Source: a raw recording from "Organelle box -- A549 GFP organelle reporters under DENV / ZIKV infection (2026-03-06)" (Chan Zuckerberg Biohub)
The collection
Live A549 human lung adenocarcinoma cells, each well carrying one GFP-tagged organelle marker (MAP4, TOMM70, VPS35, ATG101, ATP1B3 or PEX3), were imaged in 3D every 6 h on a spinning-disk confocal, in two uninfected wells, one Dengue-infected and one Zika-infected. For PEX3 there are 17 uninfected, 9 Dengue and 8 Zika fields.

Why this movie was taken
It is one uninfected control field (well A6), for comparison with infected fields; it was not chosen for any event. Left panel: GFP-PEX3, a peroxisome marker, as a maximum projection that may not span the whole cell depth; gamma 0.7, fixed contrast, brightest parts can saturate. Right panel: label-free phase of the same field, reconstructed from brightfield, one plane. No nuclear, membrane or infection marker is shown. 0.353 µm per pixel. Four frames, at 0, 6, 12 and 18 h after the first; filming began a few hours after virus was added to the infected wells. Cells can move, divide or detach unseen between frames. Bleaching, drift and focus are uncorrected. Fields of one well may overlap and are not independent replicates.

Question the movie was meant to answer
Without virus, how do the distribution and brightness of the PEX3 signal, and the number, shape and arrangement of the cells, compare across the four time points, if they change at all?

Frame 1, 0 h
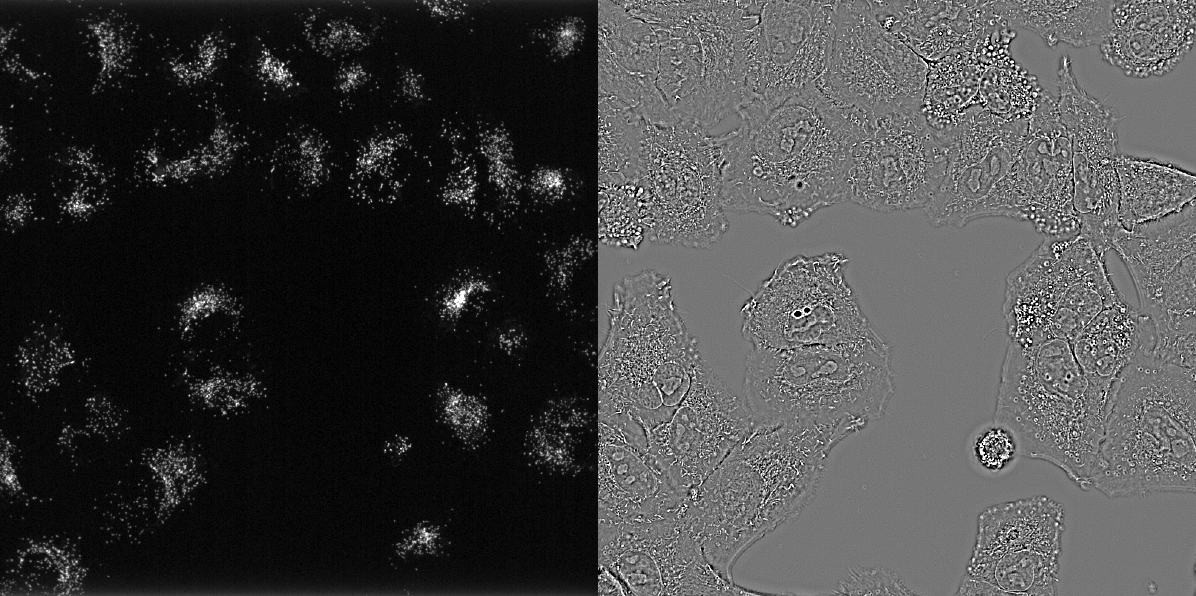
These A549 cells, a lung epithelial tumour line, carry GFP-tagged PEX3, a peroxisomal membrane protein. PEX3 docks the chaperone PEX19, which delivers newly made membrane proteins, so peroxisome assembly depends on it. Peroxisomes oxidise very-long-chain fatty acids, break down hydrogen peroxide and help make ether lipids; in other work they also host the antiviral adaptor MAVS, and Dengue and Zika capsid proteins bind PEX19 and reduce peroxisome number, though for Zika the loss did not depend on PEX19 binding (PMC8874546). This uninfected field gives one example of how the compartment varies without virus.

The cells now hold many separate peroxisomes: PEX3 marks discrete puncta with a few short rods, and little diffuse signal suggests most visible tag is on organelles. The puncta gather beside or around darker nuclear areas, often as crescents, and thin out toward the flat cell edges, as expected for organelles held and moved along microtubules. Brightness differs between neighbours, with the densest cluster in a granule-rich cell of the right-hand island; expression, cell thickness and crowding could all contribute.

The culture is subconfluent, with about 30% of the substrate open and flattened, adherent cells in islands around it, some with broad lamellae. Not all cells are fully spread. A touching pair in the upper group and a few others are studded with rounded blebs or vesicles; in other cells such folds store spare membrane when a cell rounds (PMC4807848), but stress could look the same. One rounded, refractile cell, about 13 µm across, holds only a small cluster of a few bright puncta; it could be in mitosis, dying or loosely attached.

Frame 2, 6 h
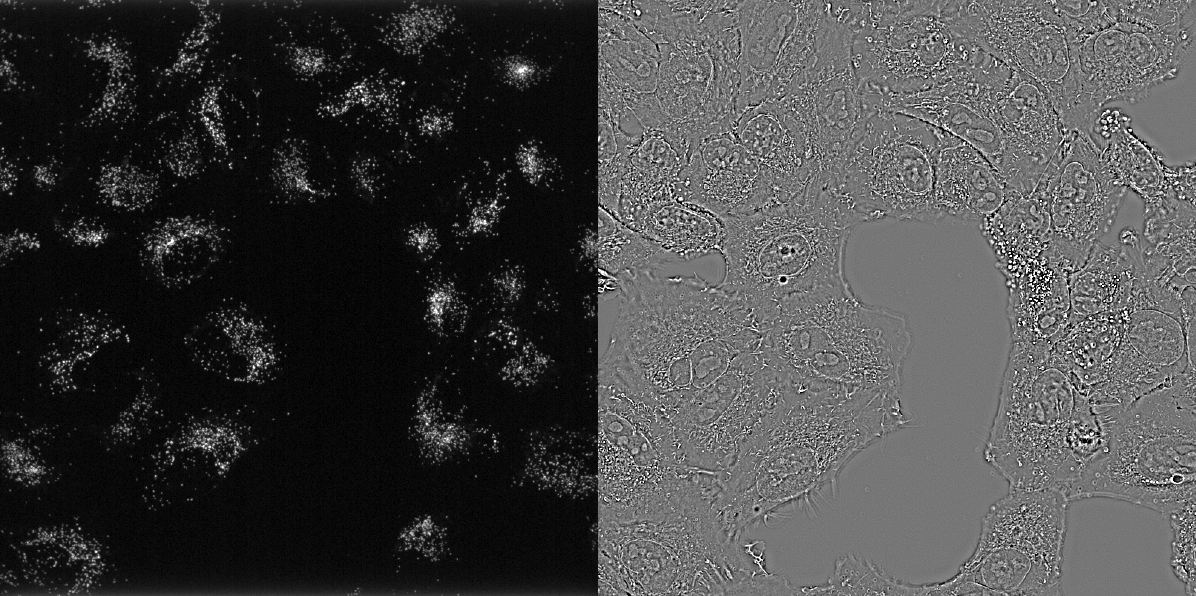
The islands have spread and joined over these 6 h, so the A549 sheet now covers more of the substrate, with open area down from about 29% to 19% of the field. Cells fill most of the gap that separated the left island from the upper group, and the lower-right cell now touches the island above it, while the right island's edge on the gap has hardly moved. Crawling and spreading best explain this. Division may contribute, since the upper group looks more crowded, but no mitosis is caught. The touching pair of blebbed cells is no longer recognisable and flat cells lie there instead, so these cells probably spread or were replaced; blebs remain on a few cells, including a small one beside the upper-right opening. Fine spikes on one lower-left cell's free edge could be filopodia or retraction fibres. The isolated round cell is gone from its spot; it may have detached, spread or joined the right-hand island, where a compact granular body now sits.

The peroxisomes moved with their cells and kept their organisation: PEX3 remains punctate and mostly juxtanuclear. In one cell bordering the gap, puncta fill the side facing open substrate and sparsely ring the nucleus, but other crescents point elsewhere, so no common polarity emerges. The brightest cluster is no longer so dense, but signal per cell-covered area is within about 6% of before, with no sign of general peroxisome loss.

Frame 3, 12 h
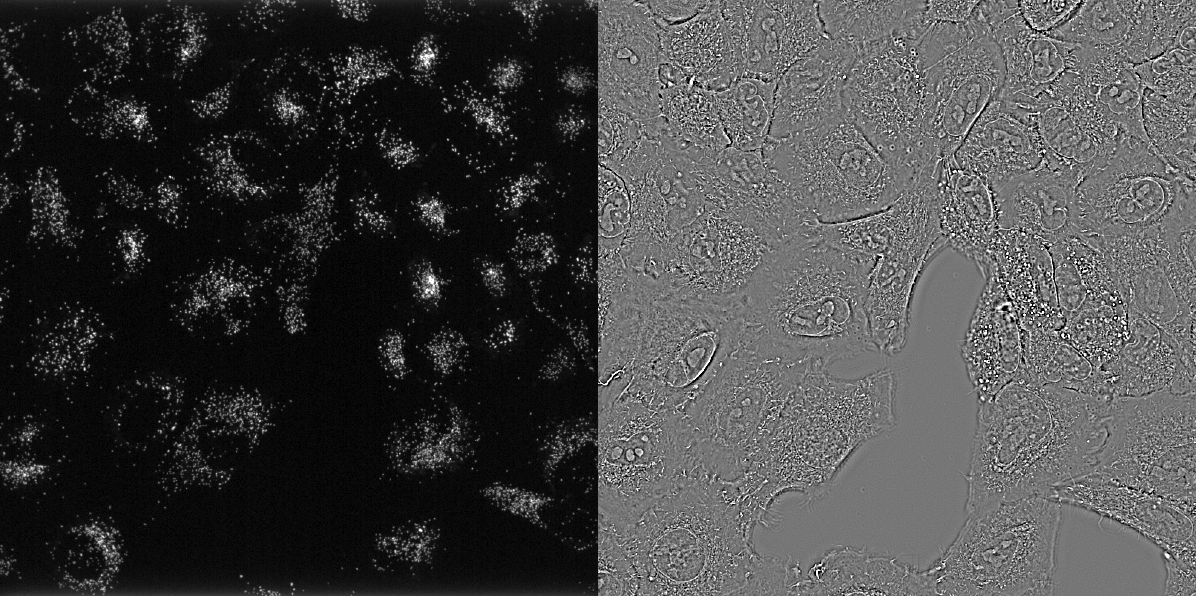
The A549 sheet keeps closing its gap, unevenly. An elongated cell, or two joined end to end since two nuclear areas are visible, now occupies much of the gap's upper end. The right island's edge has moved inward by about 7 to 17 µm, with a granule-filled cell now forming part of it, while the lower-left edge has advanced little. The open corner at upper right has also filled, and a slender cell crosses the top of the lower-right opening. The field holds more, and more tightly packed, cells. Crawling, entry from outside and divisions missed between frames could all contribute; none is caught. Spikes persist on the lower-left cell's edge, which is now concave, so retraction fibres are somewhat more likely.

Peroxisome layout appears to follow cell shape. Along the elongated cell or pair, slightly dim puncta form a broad field in the upper part and a separate group at the end beside the gap, with few over the lower nuclear area between them; microtubules probably carry them, but nothing here shows which way the tip was moving. Small, crowded cells in the right island hold compact, bright clusters. Crowding or greater thickness could stack puncta in projection, so brightness need not mean more PEX3. The signal stays punctate, with no general loss of peroxisomes.

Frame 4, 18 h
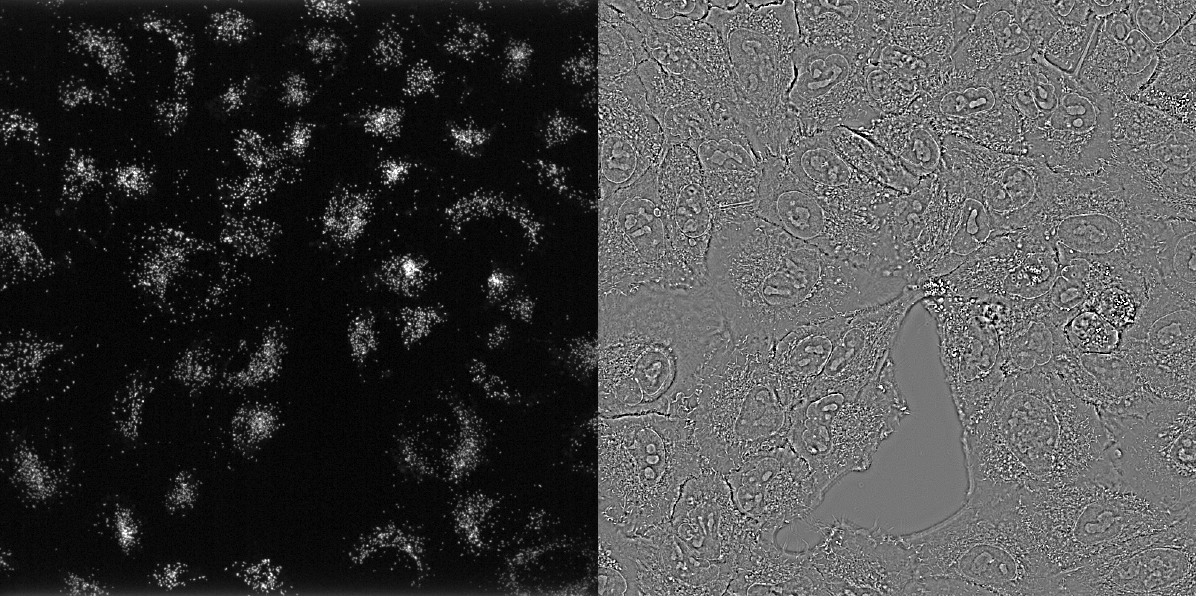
The A549 sheet is now nearly confluent, with only about 4% of the field still open: cells have closed the lower-right opening and reduced the main gap to a small triangular remnant. The two sides have met at its upper end. The upper end, the lower margin and the smooth right margin have each moved inward, the right by roughly 6 to 14 µm, whereas the irregular, lobed mid-left margin has barely advanced. The lobes suggest lamellipodial activity, but the net closure did not come mainly from there; tension, crawling or crowding from behind could drive the smooth side, and actin would be needed to test that. At the lower left, cells have moved in and nearly pinched off a rounded pocket of open substrate, still crossed by fine fibres. More nuclei fill the field, some in close pairs that could be recent daughters or binucleate cells. Two compact, granule-filled cells in the right island, pressed together, may be stressed or dying, yet still hold PEX3 puncta.

The 12 h elongated cell or pair and its peroxisome-filled tip are no longer recognisable, so that layout was probably transient. PEX3 puncta mostly form compact clusters or arcs beside nuclei, with similar brightness per cell-covered area. Across 18 h without virus, cell packing and peroxisome arrangement changed, but the compartment stayed punctate, with no obvious loss.

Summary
A549 peroxisomes need PEX3 to receive membrane proteins through PEX19, and in mammalian cells they move along microtubules with kinesin and dynein (PMC5888202), so their layout can change with cell shape. At 0 h the cells formed islands around open substrate, about 29% of the field, some still blebbed and not fully spread, with PEX3 in puncta beside or around nuclei. By 6 h cells had filled much of the gap between the islands, keeping punctate, mostly juxtanuclear peroxisomes. By 12 h an elongated cell, or two joined cells, bordered the narrowing gap with puncta spread to its end, while crowded neighbours held compact, brighter clusters. By 18 h the sheet was nearly confluent, about 4% open, and puncta lay mainly in clusters and arcs beside nuclei, as in most cells throughout. Crawling and spreading probably closed most of the space; unseen divisions and entry from outside could have added cells. The PEX3 pattern therefore suggests a stable compartment repeatedly rearranged within reshaping cells, although peroxisome synthesis, fission and turnover cannot be seen here.

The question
This movie answers the question partly. All four frames show PEX3 staying punctate and mostly near nuclei, with no obvious general loss. Signal per cell-covered area stays within about 10% of its starting value, while whole-field signal rises by nearly half as cells fill the field. Cell-to-cell variation is large in every frame. Arrangement changes clearly: islands become a nearly closed sheet, and visible nuclei rise from about 30 to about 55 by eye, with many cells smaller and more crowded. Exact cell number, peroxisomes per cell and PEX3 amount are unresolved without segmentation, given projection, saturation and uncorrected bleaching. Two other uninfected fields also closed in while keeping their signal, but a few fields cannot establish the uninfected range or any viral effect.

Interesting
1. Some granule-rich cells at the right island's inner edge hold unusually bright, compact PEX3 clusters in all four frames, though they may not be the same cells. The granules could be lipid droplets, which contact peroxisomes (PMC7344225), or stress vacuoles; thickness could explain the brightness. Confidence is low to moderate, since other granular cells are dimmer and some non-granular cells are as bright. Lipid and viability dyes with 3D intensity measurements would test this.

2. Peroxisomes often form one-sided arcs around nuclei, strikingly at 18 h. They may gather near the centrosome or be displaced by other organelles. The pattern is clear, its cause uncertain. Centrosome and microtubule labels, with dynein inhibition, would test it.

3. The gap closes unevenly: from 6 to 18 h its smooth right margin moved inward by roughly 20 to 30 µm in its upper part, while its mid-left margin, lobed by 18 h, hardly advanced. So lamellipodial-looking edges need not be the ones that close the space; contractile tension or pressure from crowded cells behind could move the smooth edge. Confidence is low from shape and 6 h steps alone; minutes-scale imaging of actin and myosin, plus laser cutting of the smooth edge, would test it.

